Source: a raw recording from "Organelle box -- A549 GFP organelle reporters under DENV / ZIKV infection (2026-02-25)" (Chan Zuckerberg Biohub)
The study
Live human A549 lung adenocarcinoma cells, each well carrying one GFP-tagged organelle marker (EDC4, MAP1LC3B, NCLN, ATP1B3 or GOLGA2), were imaged in 3D every 6 hours on a spinning-disk confocal in Dengue-infected, Zika-infected and two uninfected wells. The collection allows organelle markers and cell shape to be compared across these conditions.

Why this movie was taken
It is one of 9 fields from the Dengue-infected well C4 with this marker; nobody chose it for what it shows. Left: GFP-tagged ATP1B3, a plasma membrane marker, as a maximum projection that may not span the whole cell depth (gamma 0.7, fixed contrast; the brightest parts can saturate). Right: label-free phase, one plane, reconstructed from brightfield. There are only 4 frames, at 0, 6, 12 and 18 h after the first; filming began a few hours after virus was added, and the dose is not given. Scale 0.352 µm per pixel. No channel reports which cells are infected. Cells can move, divide or detach unseen between frames. Bleaching, drift and focus are uncorrected. Fields of one well may overlap and are not independent replicates.

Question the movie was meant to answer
Do the ATP1B3 signal and the shape, number or appearance of the cells change over 18 h in a Dengue-infected well, and if so, how?

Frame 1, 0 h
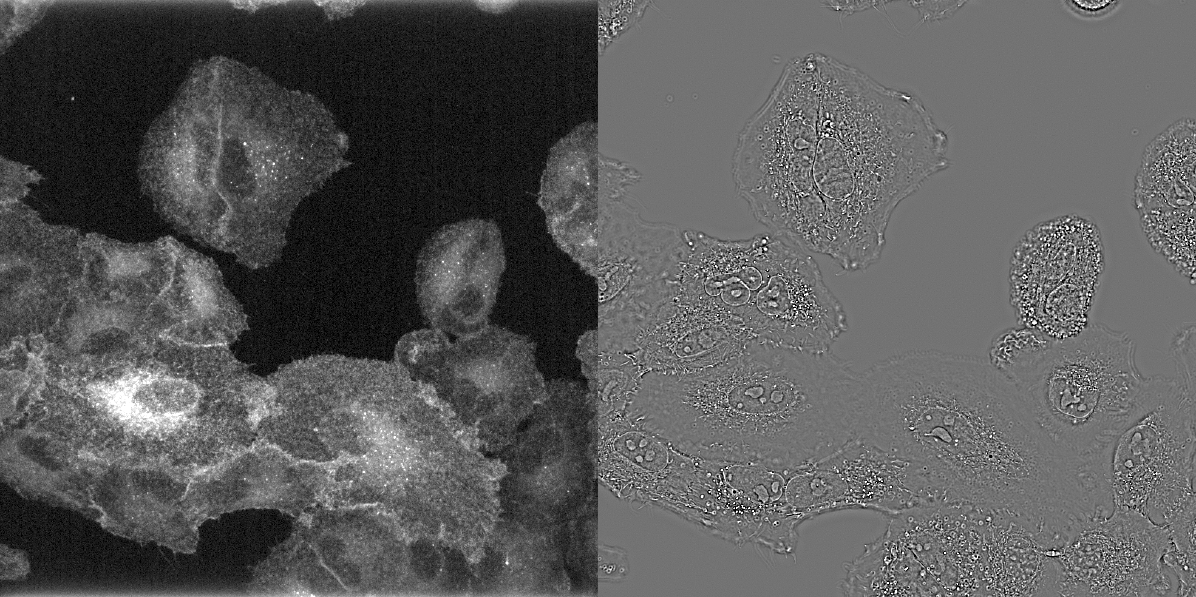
These A549 cells are lung epithelial cells, and each holds its ion balance with the Na,K-ATPase, which pumps sodium out and potassium in. ATP1B3 is a β subunit of that pump. β subunits are known to pair with the catalytic α subunit in the ER, help it fold, and travel with it through the Golgi to the surface. Dengue virus enters by endocytosis and replicates on remodelled ER membranes, so the experiment can show whether infection disturbs pump delivery, adhesion or survival.

A few hours after virus was added, most cells look healthy: they are flat and well spread in subconfluent islands, with intact nuclei and clear nucleoli. ATP1B3 covers their surfaces and thin edge protrusions, and looks brightest along contacts, including the seam between the two cells of the isolated pair, where two membranes meet and are seen edge-on. Scattered puncta are probably endosomes or other transport vesicles.

The cells already differ. One holds intense ATP1B3 around its nucleus, with a nuclear rim, which suggests an ER pool, perhaps from high expression; infection cannot be inferred. A compact, granular mass appears to hold two nuclei, so it is probably two cells packed together; it and a small granular body beside it are less spread, possibly stressed or poorly attached. This variation is the baseline for later changes.

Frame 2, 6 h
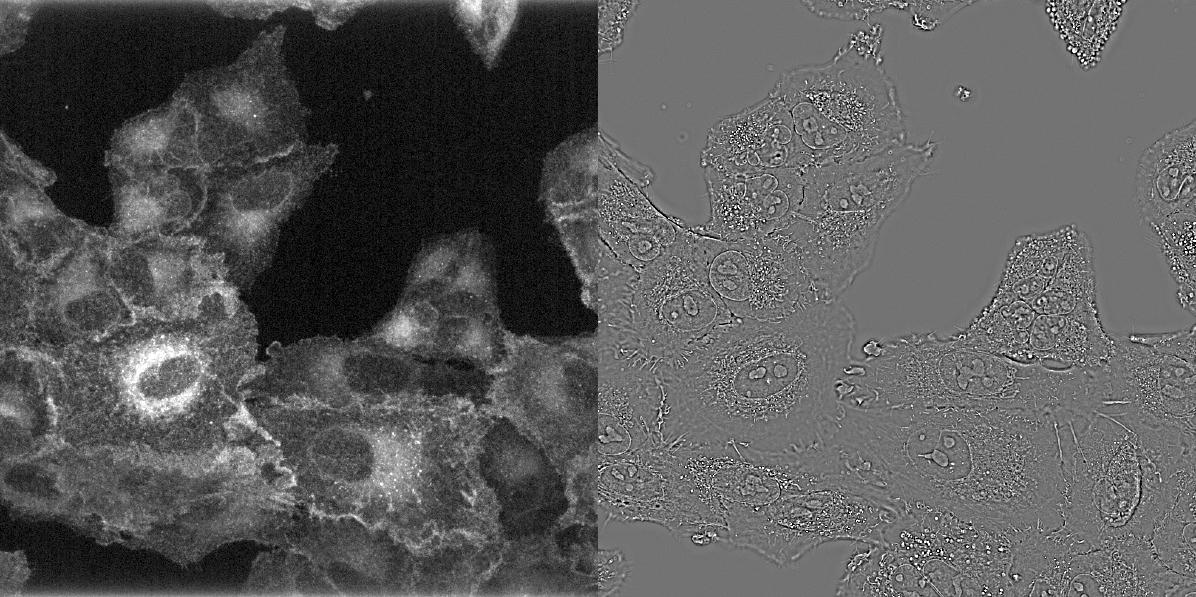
Over these 6 h the cells keep spreading, moving and probably dividing, so there is no sign yet of widespread virus-induced damage. The isolated pair has been replaced by about four smaller cells that now touch the main island. Both partners may have divided, but neighbours could also have moved in unseen. The compact granular mass I called possibly stressed is better read as viable: in its place is a flatter, angular group anchored to the island. The group holds about four main nuclei where I could see two before, and about four separate ATP1B3 pools, so both cells probably spread and divided.

ATP1B3 still marks surfaces and contacts, and brightens in irregular bands where cell margins meet, probably from overlapping or ruffled membranes. Several cells in the group that replaced the isolated pair show a diffuse pool beside the nucleus, perhaps Golgi, endosomes or simply thicker cytoplasm. The high-expressing cell keeps its perinuclear pool, now more evenly around the nucleus, which fits a lasting ER pool that has rearranged. Dengue also remodels the ER, but this cell looked this way at the start, so infection need not explain it.

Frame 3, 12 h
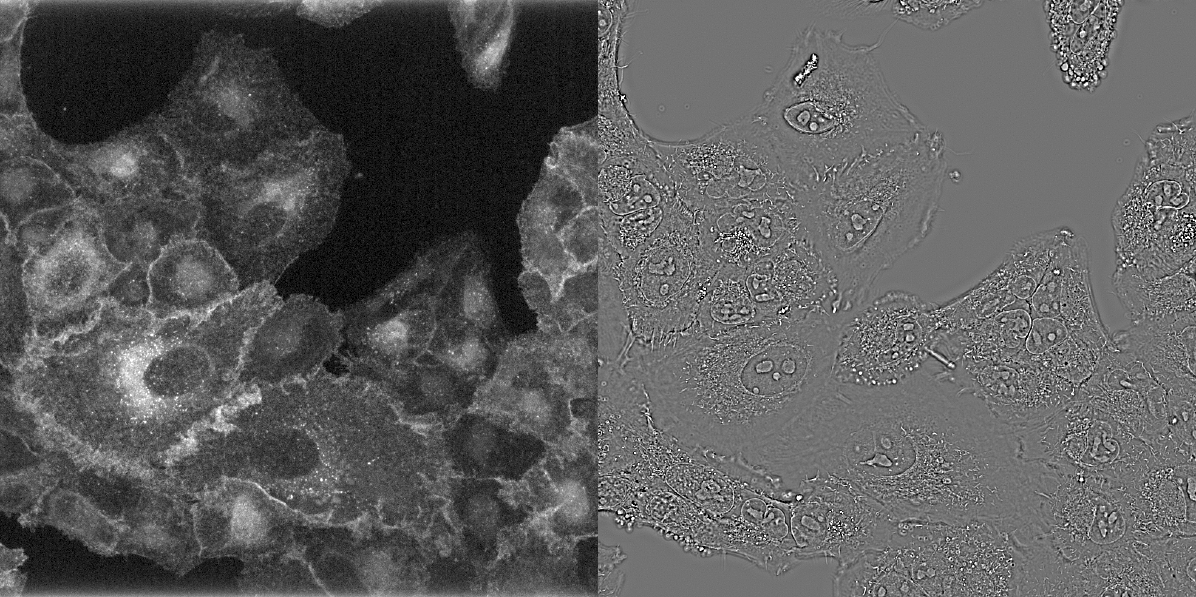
The island is still growing and tightening, so infection has not yet produced any obvious loss of cells or contacts. Smaller cells crowd its left part, and the cells at the right edge push into open space. ATP1B3 now outlines many of these cells as thin, continuous seams, as expected where neighbours press together. The dim elongated cell below the angular group is gone; two similarly dim, smaller cells sit near its place, with fine strands between one of them and the group. It probably divided, the strands being retraction fibres, though the event fell between frames.

The large punctate cell has spread wider and lost much of its diffuse pool beside the nucleus, while bright puncta remain. Thinning cytoplasm or redistributed transport vesicles could explain this. The high expresser's ring is now lopsided and dimmer, so its pool is mobile, which weakens my idea of a stable ER pool. One isolated granular cell stays narrow and vesicle-rich, perhaps stressed, but it looked similar at 6 h.

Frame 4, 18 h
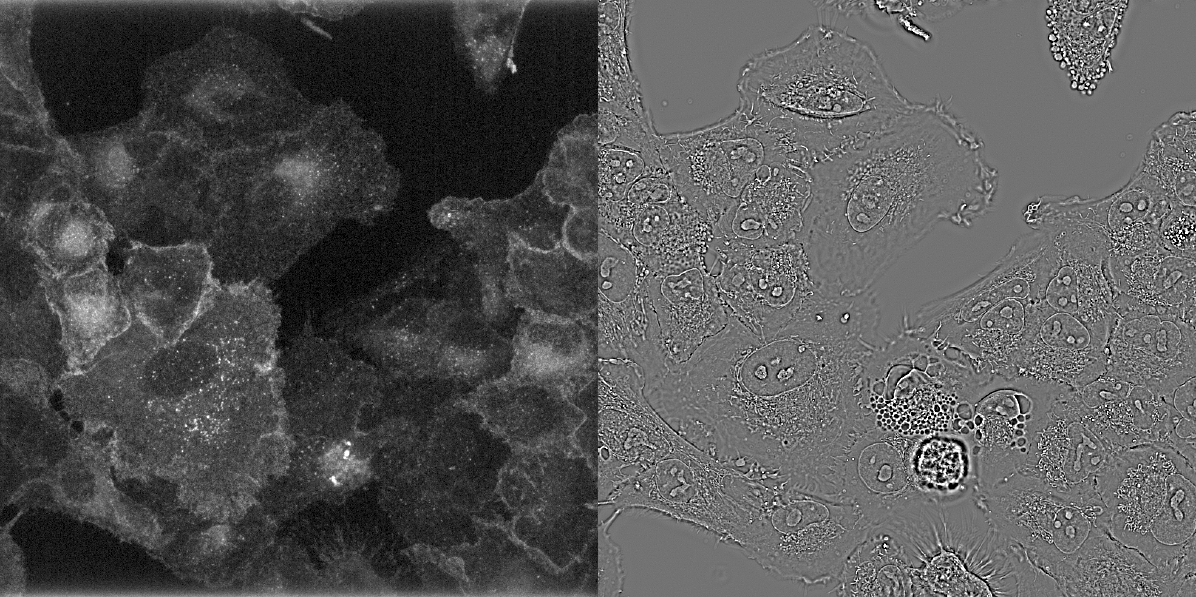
Two cells now fill with large vacuoles, a dead-looking body appears and ATP1B3 falls across the field, although most cells stay spread with intact nuclei. The vacuolated cells lie 10 to 15 µm from where the dim oval cell and its probable sister were, so they are probably the same two cells. Honeycombs of vacuoles, mostly about 2 to 4 µm wide, press against nuclei that still hold nucleoli and carry little ATP1B3, so they look like swollen internal compartments rather than apoptotic surface blebs. Zika infection is known to vacuolate human cells, with features of ER swelling (PMC7508361); Dengue may do so here, but other stress could too. Over the large punctate cell's former territory sits a round, refractile, fragmented body about 18 µm across with bright ATP1B3 clumps, probably a dead cell that died here or landed. A cell at the lower margin has pulled inward, leaving radiating retraction fibres, from mitotic rounding or stress.

Typical ATP1B3 over the cells drops by about 40% in these 6 h. Uninfected fields lose at most about a sixth over the same interval, and puncta stay sharp, so bleaching or focus alone is unlikely. The high expresser has lost its diffuse pool beside the nucleus, leaving puncta, and its contact band with the large neighbour has gone, with small gaps on its opposite side. A draining pool fits lower synthesis, and Dengue is known to repress host translation in A549 cells (PMC5225315); so quick a fall probably also needs surface pumps to be internalised or degraded. The island's right part still sends a protrusion into open space.

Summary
The Na,K-ATPase is known to need a β subunit, such as ATP1B3, to fold and reach the plasma membrane. At 0 h, spread A549 cells carried ATP1B3 over their surfaces, at contacts and in puncta, and one had a bright perinuclear pool. By 6 h the isolated pair had given way to about four smaller cells joined to the island, and a compact granular mass with two nuclei to a flatter group with about four, probably through division and migration. At 12 h the island was more crowded, with ATP1B3 in continuous seams between many cells. At 18 h most cells remained spread with intact nuclei, but two cells, probably the dim oval cell and its sister, were full of large vacuoles, and a round, fragmented, refractile body lay beside them over the large punctate cell's former territory. Which cell died, if it came from this field, is unclear. ATP1B3 had dropped across the field, and the high expresser's diffuse pool had become scattered puncta.

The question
The movie answers it partly. Cells cover about 60% of the field at 0 h and nearly 80% at 12 h, so the culture can expand in the infected well, although migration contributes. Typical ATP1B3 over the cells falls only slightly to 12 h, then by about 40%, to roughly half its starting level. Two other fields of this Dengue well also fall to about half over 18 h, whereas three uninfected fields end between 25% below and about 10% above their start. The loss is therefore unlikely to be bleaching alone and is associated with the infected well, but all three Dengue fields come from one well. Vacuolated cells, a probable death and one retracted cell with radiating fibres appear here only at 18 h. Similar honeycomb vacuoles occur in another field of this well and were not found in the three uninfected fields at 18 h; a blebbed body and rounded cells with retraction fibres do occur in uninfected wells, so these are not specific. Widespread loss of cells or adhesion does not occur. Whether Dengue causes any change in a given cell cannot be answered, because infected cells are unmarked and frames are 6 h apart.

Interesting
1. ATP1B3 halves in the Dengue well but not in the uninfected fields. I am fairly sure of the drop, less of its cause. Others found ATP1B3 at half the mock level in the nuclear fraction of Dengue-infected A549 cells at 28 h, a fraction that may include perinuclear membranes (PMC3966871), and Dengue represses host translation (PMC5225315). Well differences or altered cell height remain possible. Test with replicate wells, full-depth stacks, a membrane dye and viral antigen staining per cell.

2. The two vacuolated cells are probably sisters, which would fit an infection or stress inherited from their parent. The vacuoles carry little ATP1B3, so they are probably swollen internal compartments rather than plasma membrane blebs. Zika is known to cause such vacuolation (PMC7508361), but confidence that Dengue did so here is low. Test with ER and lysosome markers, viral antigen staining, a caspase reporter and frequent imaging to confirm the lineage.

3. The high expresser's pool goes from ring (6 h) to lopsided (12 h) to puncta (18 h), while small cells left of the island keep bright outlines and pools. I am fairly sure of the change, but not whether it reflects export, endocytosis or lower synthesis. Cells at different stages of infection could explain the unevenness. Test with Golgi and endosome markers, pulse-labelled ATP1B3 and viral antigen staining.

